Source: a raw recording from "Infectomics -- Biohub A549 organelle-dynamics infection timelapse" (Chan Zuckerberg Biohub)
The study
Live A549 human lung adenocarcinoma cells were imaged in 3D over time on Mantis, a correlative label-free and light-sheet fluorescence microscope, as uninfected controls (well B2), with dengue virus at MOI 5 (B3) or with Zika virus at MOI 5 (B4). Each well has 81 fields.

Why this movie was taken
It is one field of a systematic collection pairing label-free images with fluorescent reporters under infection; it was not chosen for what it shows and may be uneventful. Left panel: fluorescence, green = CAAX-mScarlet (plasma membrane), magenta = H2B-IFP (nucleus). Right panel: label-free phase of the same field, one plane. There are 11 frames, 120 min apart, from 5 to 25 h after infection (taking the archive's 'hours post perturbation' as the first frame); 0.260 µm per pixel. Virus was added before filming. Fluorescence is a projection that may not span the cells' whole depth, shown at gamma 0.7 with fixed contrast; the brightest parts can saturate. Bleaching, drift and focus were not corrected. No channel reports which cells are infected. Fields of one well can overlap, so they are not independent replicates.

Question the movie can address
What, if anything, changes in cell shape, plasma membrane, nuclei, cell number and phase texture over these 20 h in a dengue-exposed well, and does it differ from uninfected wells?

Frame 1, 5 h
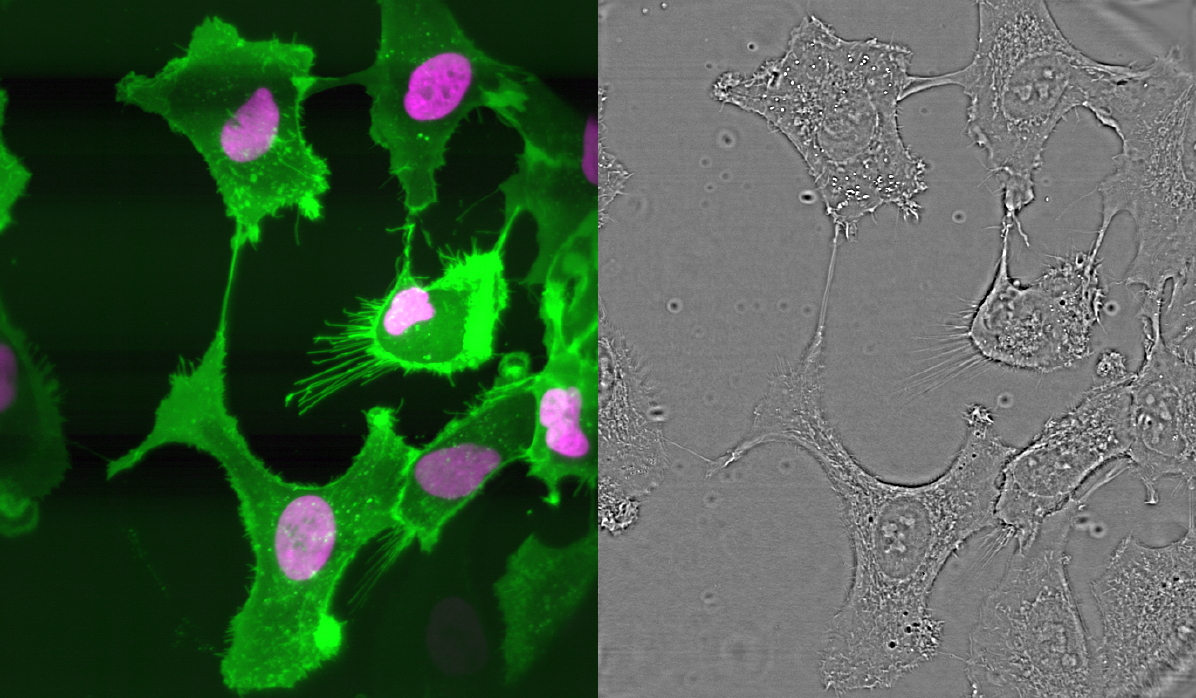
These A549 cells are migratory lung epithelial cells that keep remodelling their cortical actin, adhesions and membrane as they spread, crawl and divide. CAAX-mScarlet, held in the membrane by its lipid anchor, outlines their surface, and H2B-IFP marks chromatin. In other work, dengue enters by endocytosis, fuses from acidified endosomes and replicates on remodelled ER membranes, with new virions typically released from about half a day onward. The movie asks whether that burden alters shape, nuclei or survival, but no channel shows which cells are infected.

At 5 h the cells look viable and adherent. Most are flat and sparse, and some are joined by thin tethers, probably left as neighbours moved apart. The compact central cell has a fan of long, straight fibres on one side and dense CAAX signal on the other, where membrane is probably folded or piled up. The fan suggests retraction fibres left by a withdrawing edge, though filopodia are possible. Its nucleus is indented and off-centre, and a neighbour's is bilobed or overlapping another; neither is evidence of infection. Interphase nuclei show nucleoli in phase, and the upper-left cell holds many refractile granules, perhaps lipid droplets or endolysosomes. Some cells barely express the reporters, so phase is needed to count them.

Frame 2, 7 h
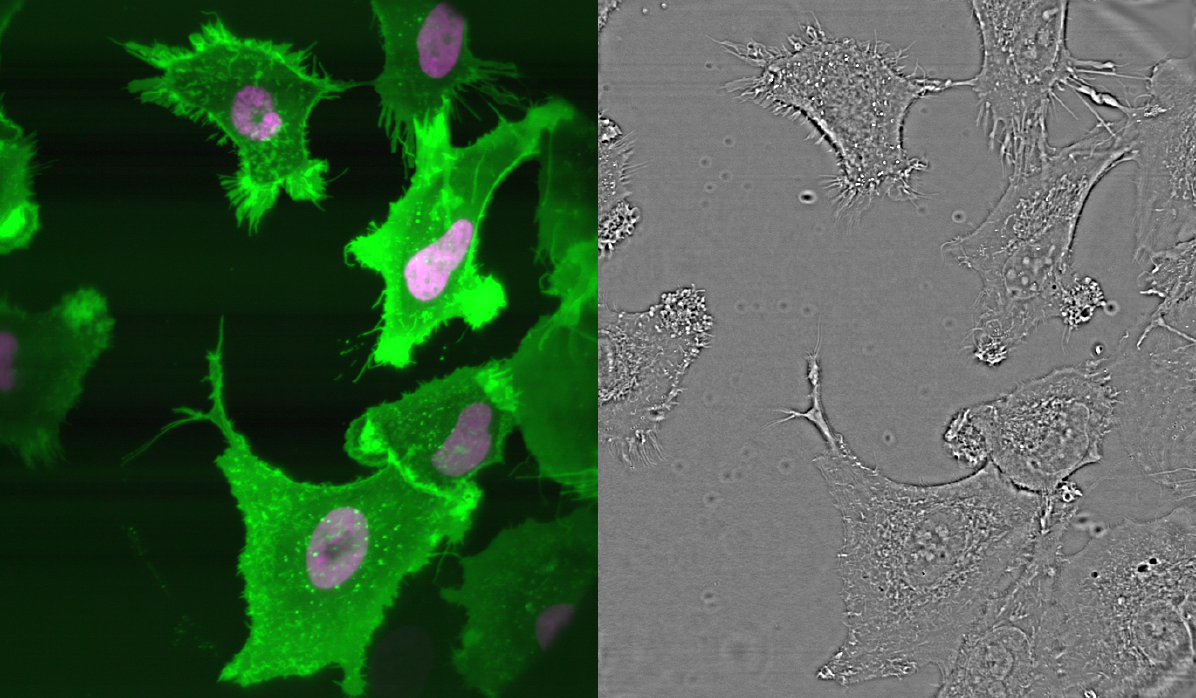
The cells are respreading and breaking contacts, the ordinary motile behaviour of sparse A549 cells, and the upper-left cell may be entering mitosis. The compact central cell, identified by its strong reporters and position, has flattened and stretched up toward its neighbours. Its indented nucleus is now long and smooth, probably drawn out as cytoskeletal tension from spreading reaches the nuclear envelope, so the earlier indentation was reversible. Dense CAAX signal now sits in separate lobes at its margin; two are rough in phase and probably ruffled or folded membrane. Short fibres and detached puncta remain where the fan stood, favouring retraction fibres over filopodia.

The tether between the upper-left and lower cells has parted. The lower cell keeps a thin, branched remnant while its body broadens, as if that arm lost its anchorage and was pulled in. The upper-left cell has drawn in, leaving a fringe of fibres. Its H2B-IFP has become coarsely mottled with one bright clump, its nucleus has shrunk from about 260 to 190 µm², and its nuclear outline and nucleoli are lost in phase. That fits chromatin condensing in prophase or prometaphase as the cell thickens, though no metaphase plate is visible and abnormal condensation is possible. The bilobed nucleus is no longer visible, and its fate is unclear across the two-hour gap. Nothing here points specifically to dengue.

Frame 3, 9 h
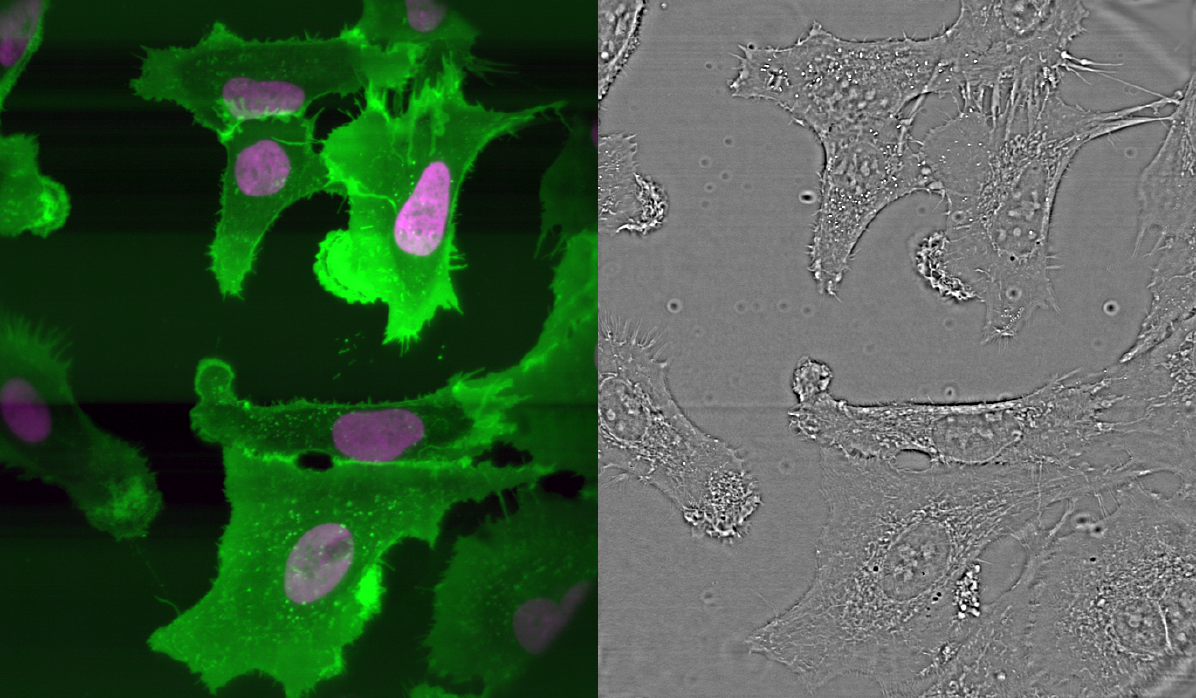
The cells are polarising and making new contacts, and the upper-left cell has probably divided. Two nuclei now lie where it had one, each in its own outline; together the two cells fill its former ground, both carry its refractile granules, and nucleoli are distinct in both. Coming two hours after its chromatin looked condensed, this is best read as two daughters that have already respread. The alternative, a cell that migrated in, stays open because no plate or anaphase was caught and each nucleus carries about as much H2B-IFP signal as the earlier one rather than half.

The central cell has advanced toward its upper neighbours and spread a broad sheet against one of them. Its right-hand lobe has gone, and a scalloped, CAAX-dense lobe now projects from the opposite side, rough in phase and probably ruffling, so these lobes turn over within hours. The membrane puncta it left on the substrate remain in place, supporting retraction debris.

The cell above the lower cell has elongated along its edge, leaving small gaps. Its nucleus, waisted at 7 h, is now a smooth oval, consistent with reversible deformation as the cell stretched. The lower cell's branched arm is gone, probably retracted. None of this is dengue-specific.

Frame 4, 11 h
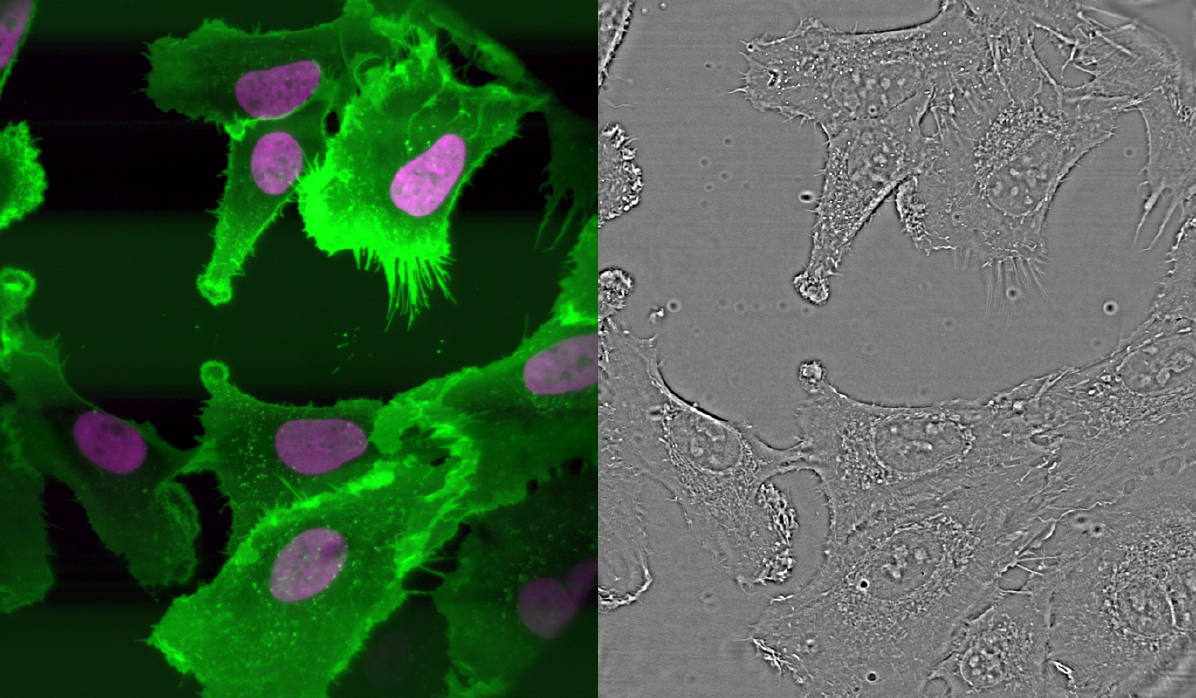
The central cell is pulling in its rear as it moves toward its upper neighbours. The tail it had at 9 h has withdrawn, and a fan of straight CAAX-mScarlet fibres now crosses the ground that tail covered. This strongly supports retraction fibres: membrane tubes still anchored at old adhesions, probably thinning later into puncta like those still on the substrate. Its nucleus has moved along and become a shorter oval, probably as tension eased, and the scalloped lobe has merged into a broad CAAX-dense margin.

Below, the middle cell has broadened and closed the gap along its lower neighbour, whose edge has drawn back and now carries dense, probably ruffled or overlapping membrane. A cell from the left has crawled in and joined the middle cell by a thin bridge, and another nucleus has entered from the right, so migration alone can raise the count here. Nucleoli stay distinct, with no evident death or dengue-specific change.

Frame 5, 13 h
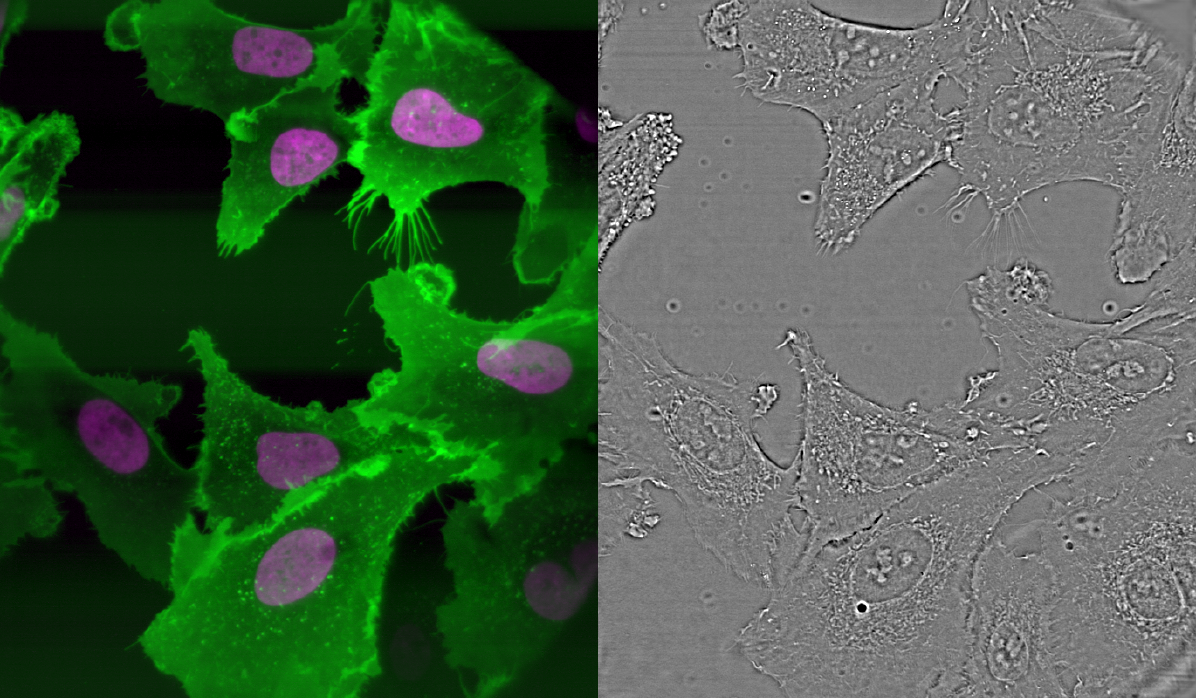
The cells are now closing the gap between the two groups. The cell that entered from the right has spread a broad lamella up toward the central cell, and its nucleus has followed. A ring of dense CAAX-mScarlet at the front, rough in phase, is probably a ruffle. It has crawled over some of the left-behind membrane puncta, while the uncovered ones remain in place.

The central cell has lost its scalloped, CAAX-dense margin as it flattened, which fits folded membrane being drawn out into a wider sheet. Its rear has pulled back further between anchored points, leaving a concave edge. The fibre tips have shifted with it, and some fibres now curve, so old anchors probably released and new fibres formed. Its nucleus tapers to one side, another likely reversible deformation.

The neighbouring upper cell's tail has shortened and lost its rounded tip. No cell is visibly dying, and nothing is dengue-specific at 13 h, when virion release could be starting.

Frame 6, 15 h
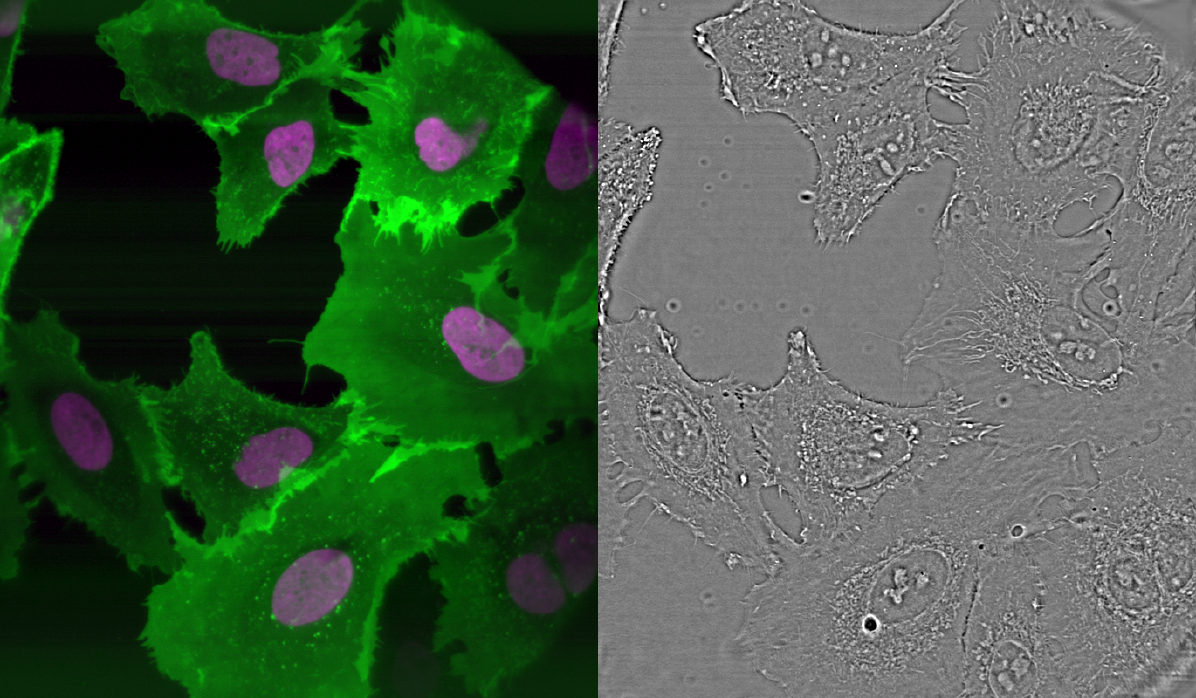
The two groups have now joined: the cell that entered from the right has spread its lamella across the gap to the central cell and along the lower cells. Its front ruffle is gone, and CAAX-mScarlet is now even across a broad, smooth-edged sheet, as expected if folded membrane was drawn out and the cell thinned. Phase shows fine filaments fanning from its nucleus toward the free edge, perhaps mitochondria or cytoskeletal bundles.

Where the sheet meets it, the central cell has lost its long fibres and carries a short, ragged, CAAX-dense margin, probably withdrawn or overlapping membrane. Most of its H2B-IFP signal is now in a compact lobe with a dim smear beside it, while phase shows a wider nuclear outline with nucleoli. Part of the nucleus may lie outside the projected depth; alternatively it is strongly deformed, so this alone is not evidence of death or infection.

The middle and left cells have widened their contact. No cell is clearly dividing or detaching.

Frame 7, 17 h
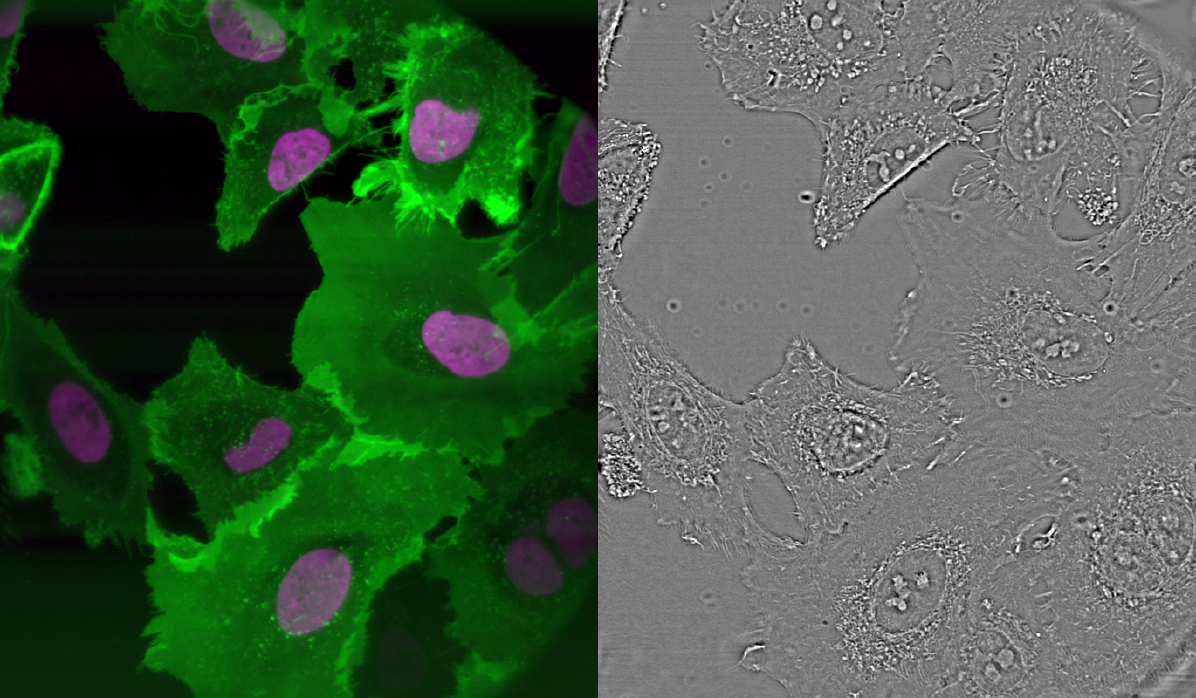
The cell that entered from the right keeps spreading into the open space, while the central cell contracts beside it. The spreading cell's thin edge projections are gone and its smooth front has bulged forward, with even CAAX-mScarlet marking a thin sheet.

The central cell has narrowed, and its CAAX-dense margin has split into a folded side lobe, a fringe of fibres and a rounded lobe that is rough in phase. Pulling in between persistent adhesions would pile membrane up this way. Its H2B-IFP now fills a broad, notched nucleus, so the 15 h appearance was transient and argues against nuclear breakdown. The middle cell now shows a similar mismatch: H2B-IFP fills a compact, bent area inside a rounder phase outline, perhaps through deformation or incomplete depth coverage.

The neighbouring upper cell has straightened its free edge, probably under cortical tension. A compact, granular body without visible H2B-IFP appears at the left border; it could be a retracted lobe or a dying fragment. Nothing is dengue-specific.

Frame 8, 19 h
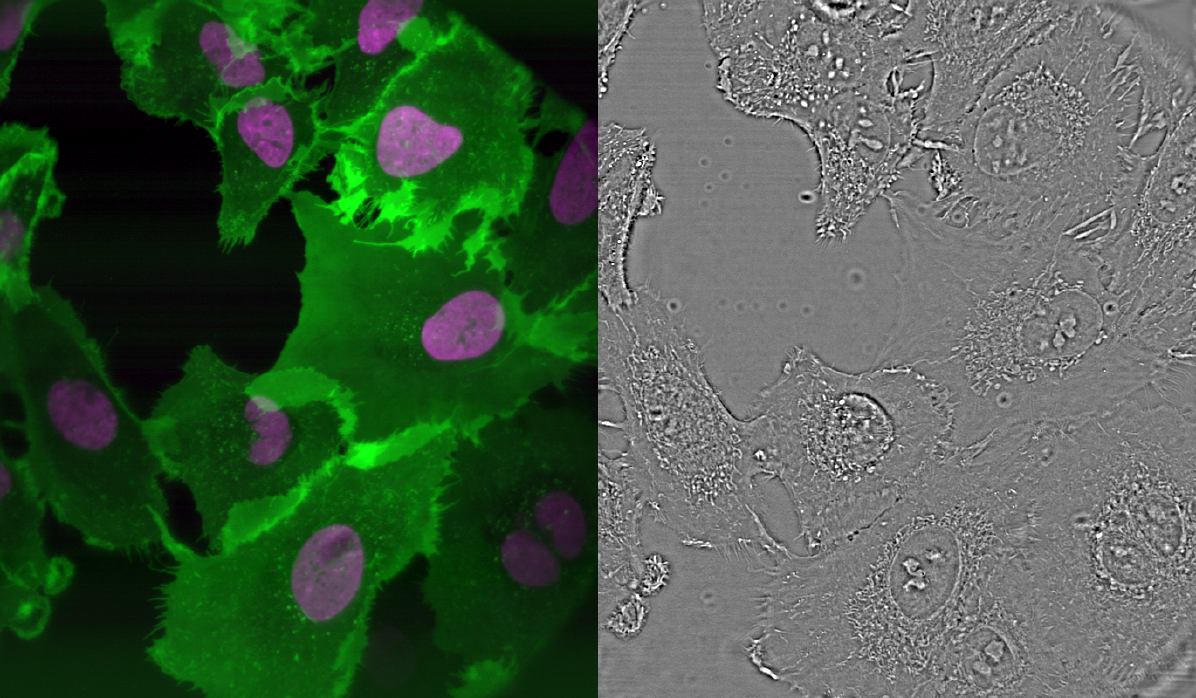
The spreading cell has stopped bulging outward and now holds its free edge as a smooth, inward arc between the neighbouring upper cell and the middle cell. Such arcs usually form when contractile actin pulls a thin sheet between fixed anchors. It now overlaps the middle cell: a CAAX-dense band crosses part of that cell's nucleus, probably stacked membranes adding in the projection.

The central cell has reversed its contraction. It has widened, its notched nucleus is broader with one tapered side, and its folded lobes have become a ragged margin with branched projections and one long fibre over the spreading cell, closing the gap between them. The neighbouring upper cell has shortened and lost its straight edge.

The middle cell's H2B-IFP remains notched inside a rounder phase outline, so this mismatch is persisting; perinuclear organelles may be indenting the nucleus. At the left border, rounded, CAAX-rimmed bodies now lie beside a cell with a dim nucleus, favouring lobes of that cell, though blebbing is possible. Nothing is dengue-specific.

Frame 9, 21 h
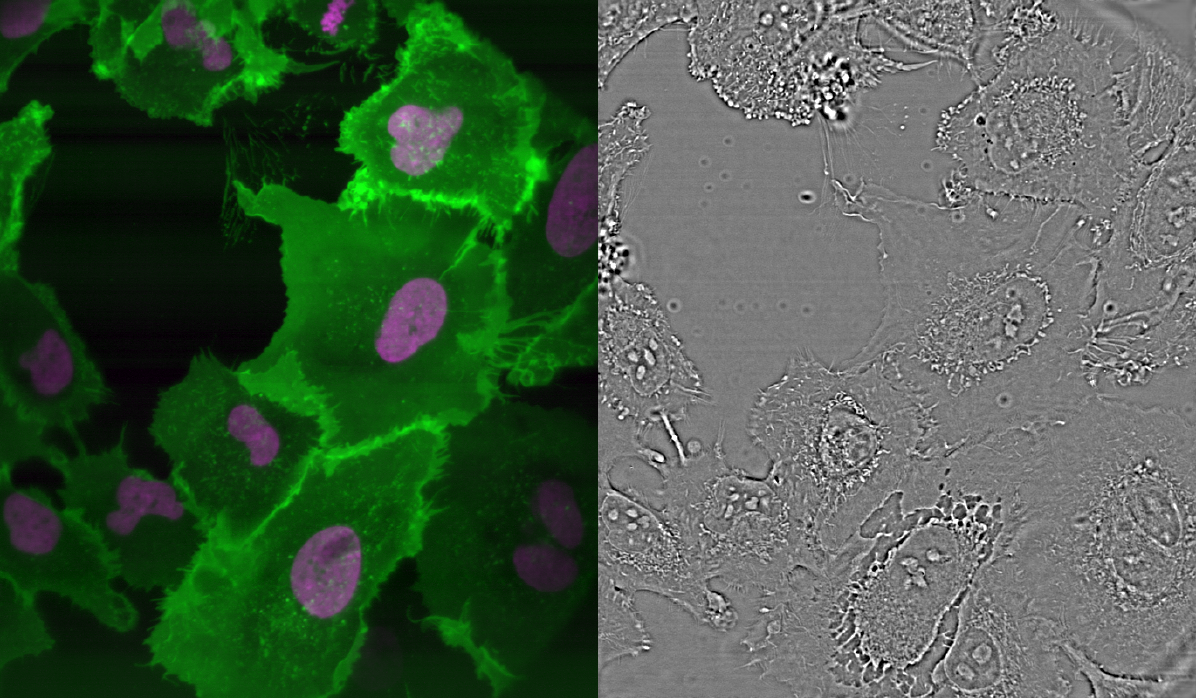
The neighbouring upper cell is probably dying. Its tail and body have gone, its nucleus, clear at 19 h, is no longer in the projection, and a refractile, blebbed clump lies at the edge of the upper group. In phase, straight fibres converge on that clump from the cell's old footprint, where branched CAAX-mScarlet fibres and puncta remain. Rounding up before mitosis would also leave such fibres, but the clump is irregular rather than a smooth sphere. The spreading cell is claiming the vacated ground with a pointed corner, and its nucleus has turned and lengthened.

At the top, one nucleus is compact, bright and irregular in a cell ringed by short fibres, consistent with prometaphase or metaphase chromatin, though pyknosis is not excluded.

The central cell has drawn its ragged projections into a narrow, dense margin. Its nucleus is now deeply lobed, with CAAX-dense spots over it, perhaps surface folds or internal membranes.

The left cell has probably divided. Where it lay there are now two smaller cells, one higher and one against the middle cell, joined by a thin link. Their nuclei, knobbed and lobed as newly re-formed nuclei can be, measure about 175 and 210 µm² against 280 µm² before, and together carry about its H2B-IFP signal. A third cell has entered below them from the left border. Ragged spaces ring the lower cell's nucleus in phase, perhaps an overlapping cell or early vacuolation. None of this identifies dengue.

